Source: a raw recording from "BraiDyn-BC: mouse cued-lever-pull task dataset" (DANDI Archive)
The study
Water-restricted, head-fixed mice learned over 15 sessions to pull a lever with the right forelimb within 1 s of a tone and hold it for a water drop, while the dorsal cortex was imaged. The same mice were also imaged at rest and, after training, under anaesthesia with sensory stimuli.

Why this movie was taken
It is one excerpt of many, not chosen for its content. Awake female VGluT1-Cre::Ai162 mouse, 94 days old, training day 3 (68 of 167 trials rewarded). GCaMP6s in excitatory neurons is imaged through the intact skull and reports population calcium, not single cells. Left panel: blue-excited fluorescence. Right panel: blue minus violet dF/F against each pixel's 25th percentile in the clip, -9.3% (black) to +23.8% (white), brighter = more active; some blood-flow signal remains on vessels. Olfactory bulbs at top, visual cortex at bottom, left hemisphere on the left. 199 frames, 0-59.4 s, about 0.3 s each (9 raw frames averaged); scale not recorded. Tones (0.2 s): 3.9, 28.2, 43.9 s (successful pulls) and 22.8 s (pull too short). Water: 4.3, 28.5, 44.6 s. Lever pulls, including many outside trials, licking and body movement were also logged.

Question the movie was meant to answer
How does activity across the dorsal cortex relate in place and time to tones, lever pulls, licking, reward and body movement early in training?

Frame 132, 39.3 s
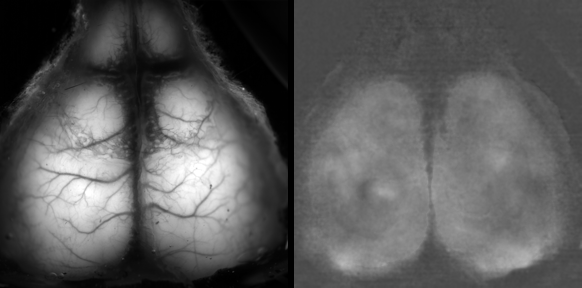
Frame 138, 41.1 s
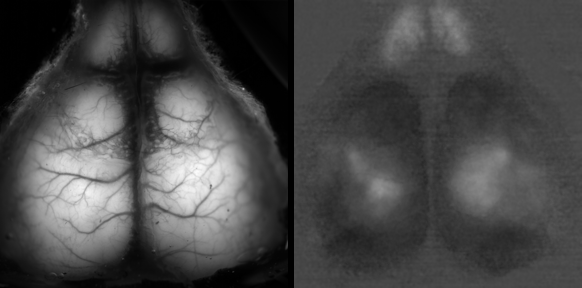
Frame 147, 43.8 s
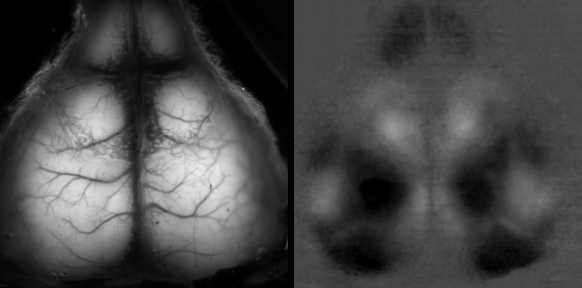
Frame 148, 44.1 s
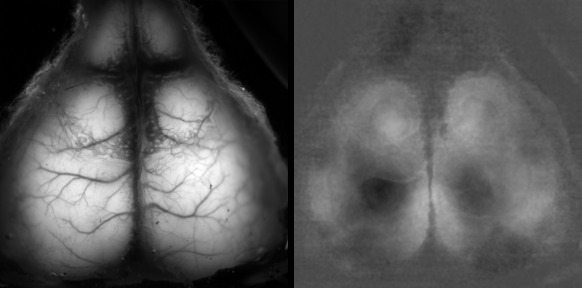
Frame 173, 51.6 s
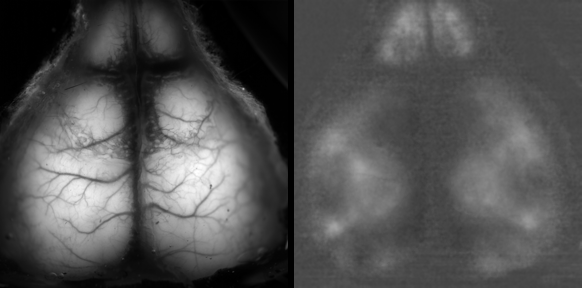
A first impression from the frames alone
A sharply bounded medial frontal module flips from local peak to local low as a movement bout starts. Seen: paired round foci are the most active frontal spots at 43.8 s, and the left one is still a bright disc at 44.1 s. By 45.6 s, during the rewarded pull, about the same left site is a dark disc inside otherwise active frontal cortex. A similar dark disc appears at 4.8 s during the first rewarded pull and faintly at 35.4 s during an untimed bout. A bright one returns at 55.2 s at bout onset. The notes describe a diffuse medial frontal rise and fade, not one discrete module that reverses. Inference: a population active in the pause or at initiation is suppressed once movement runs, as a preparatory or action-withholding population would be. Inference: the dark disc could also be a plain decline made visible by active surroundings, or partial outlining by a curved vessel.

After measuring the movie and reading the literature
Frontal patch bright in pauses, dim during movement
In one minute of recording from one mouse, a small patch on each side of the frontal cortex was brighter than its surroundings before bouts of licking and lever pulling (7 of 7 bouts on the left, 6 of 7 on the right) and dimmer than them during all 7, largely because the neighbouring cortex rose more, and silencing of the patch was not shown.

Tests the strong claim needs could not be run (atlas, raw violet channel, whisker video, all bouts of the session), and the full reversal was not a both-sides majority in any of four other awake movies. What follows concerns one mouse and one minute.

A medial frontal patch on each side changes its standing relative to its neighbours as the mouse goes from pausing to moving. At 43.8 s both sides stand 5-6% dF/F above a surrounding ring; by 45.0-45.3 s they are 3-4.5% below it. Bright and dark patches coincide on the right and partly overlap on the left (IoU 0.45-0.46). The first reader saw this correctly.

It recurs. At seven bouts after a pause the patch went from relatively bright to relatively dim in 7/7 on the left and 6/7 on the right; 0/179 circular shifts matched the drop, and the difference fell as body movement rose (rho -0.79, -0.70). Blue fluorescence alone reverses while the violet estimate hardly changes. The rise begins before the tone, and similar peaks occur without tones.

Suppression is not shown. During all 7 bouts the patch stays above the clip's lower quartile, a weak criterion, and on average it rises, less than the ring. It falls in absolute terms at 44 s, but decay of a slow signal looks the same. Subtracting a faster-rising surround alone makes a dark disc. The bright phase is usually broader than a module and runs along the midline. Nor is preparation shown: on day 1 bright peaks occur without recorded movement afterwards, and the patch also brightens relative to its ring under anaesthesia. I favour a pause-related frontal signal overtaken by stronger somatomotor recruitment.

The dim half is the more general. Same mouse, day 1: dim in 3/3 bouts, reversal 2/3 left and 1/3 right, with dark discs visible near 24 and 37.5 s. #60: dim 10/11 on both sides, reversal 4/11. #48: dim 11/15 and 14/15, reversal 8/15 and 9/15. #63: no effect. Sites in those three mice were placed by eye.

The data paper says secondary motor cortex returns to baseline faster than primary motor and somatosensory cortex after a pull; its Fig. 7 maps may show more. The nearest known result is whisker motor cortex, where many upper-layer neurons reduce firing at whisking onset and layer 5 rises beforehand, at published coordinates near my rough estimate. What remains new is the mesoscale centre-surround map in this clip. Area, whisking, cause and any withholding role are untested.

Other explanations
1. Active suppression of a preparatory or withholding population. For: absolute fall from 11.6% (44.1 s) to 6.4% (44.7 s) on the left; centre falls 4.4 and 3.2 on day 1 (n = 3). Against: centre stays above the clip's lower quartile in all 7 bouts here and rises on average; in #60 and #48 it correlates positively with load (0.70-0.81); slow indicator decay looks the same. About 10%.
2. Contrast only: flat or decaying patch with active surroundings. For: fits the dark half in #60 and #48. Against as a full account: bright phase before bouts here, and residual correlation with load after regressing out the annulus (-0.74, -0.52). It overlaps the best explanation.
3. Blood flow, violet subtraction or vessel outline. For: midline vessels brighten at bouts; a vessel borders the left disc; violet follows load; on day 1 the violet term supplies about a third of the dark phase. Against: blue alone reverses in this clip; no comparable vessel round the right disc. Blue also carries some haemodynamics, so not fully excluded. About 7%.
4. Tone response. Against: rise begins by 43.5 s, and peaks occur without tones. About 3%.
5. Brain displacement. Against: smooth bilateral discs, bright phase before movement. I did not measure residual motion. About 3%.

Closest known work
Nearest: PMC5196025 (opened, passages): mouse wM1; layer 5 firing rises before whisking, 48.7% of layer 2/3 units decrease at onset and 67.6% during whisking. Same direction, possibly the same area; differs: electrodes, whisking, no map.
PMC12307678 (opened): same dataset; MOs returns to baseline faster than MOp and somatosensory areas after a pull. Differs: area averages, no bright phase before bouts.
PMC10120783 (opened, passages): wide-field; anterior M2 connectivity falls before spontaneous locomotion and rises at onset; activation is widespread at start, S1 largest in steady walk. Differs: locomotion; activation falls marginally before starting.
PMC9671502 (opened, passages): wide-field, self-initiated lever pulls predicted seconds ahead; motor cortex inhibited beforehand. No focal medial frontal reversal in the passages read.
PMC8285666 (opened, passages): wide-field; orofacial cortex deactivates after a whisker cue while secondary whisker motor cortex and ALM are excited.
PMC12871110 (opened, passages): wide-field motifs with spontaneous forepaw movement; no match found.
Left as new: a mesoscale map, in one mouse and one clip, of the bilateral centre-surround sign change at bout onset.

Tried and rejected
Could not be run: atlas registration, raw violet frames, whisker video, all bouts of the session, two-photon. Violet is only an estimate (rebuilt 8-bit blue minus corrected).
Rejected: violet as sole source; tone response; chance alignment (0/179 shifts).
Came out against the claim: #63 shows no drop (-0.01 left, +0.07 right); moving the site by up to 12 px did not rescue it (best 0.40, 0.61). Sites in three other mice were placed by eye, so misplacement is possible. Day 1 was registered by vessels (r = 0.93) but has n = 3 bouts, two timed only from the 2-s load sensor; shift test 4/179 and 7/179. One #60 bout had a centre mean of -0.3%.
Could processing produce it? No depth projection, but light from all layers is pooled. The 9-frame average (0.3 s) cannot order faster events or separate tone from movement at 43.8-44.1 s. The 25th-percentile baseline comes from the same 60 s, so 'above baseline' is a weak test of suppression. Centre-surround subtraction makes any faster-rising surround look like a dark disc. The excerpt is one minute of a 30-minute session.

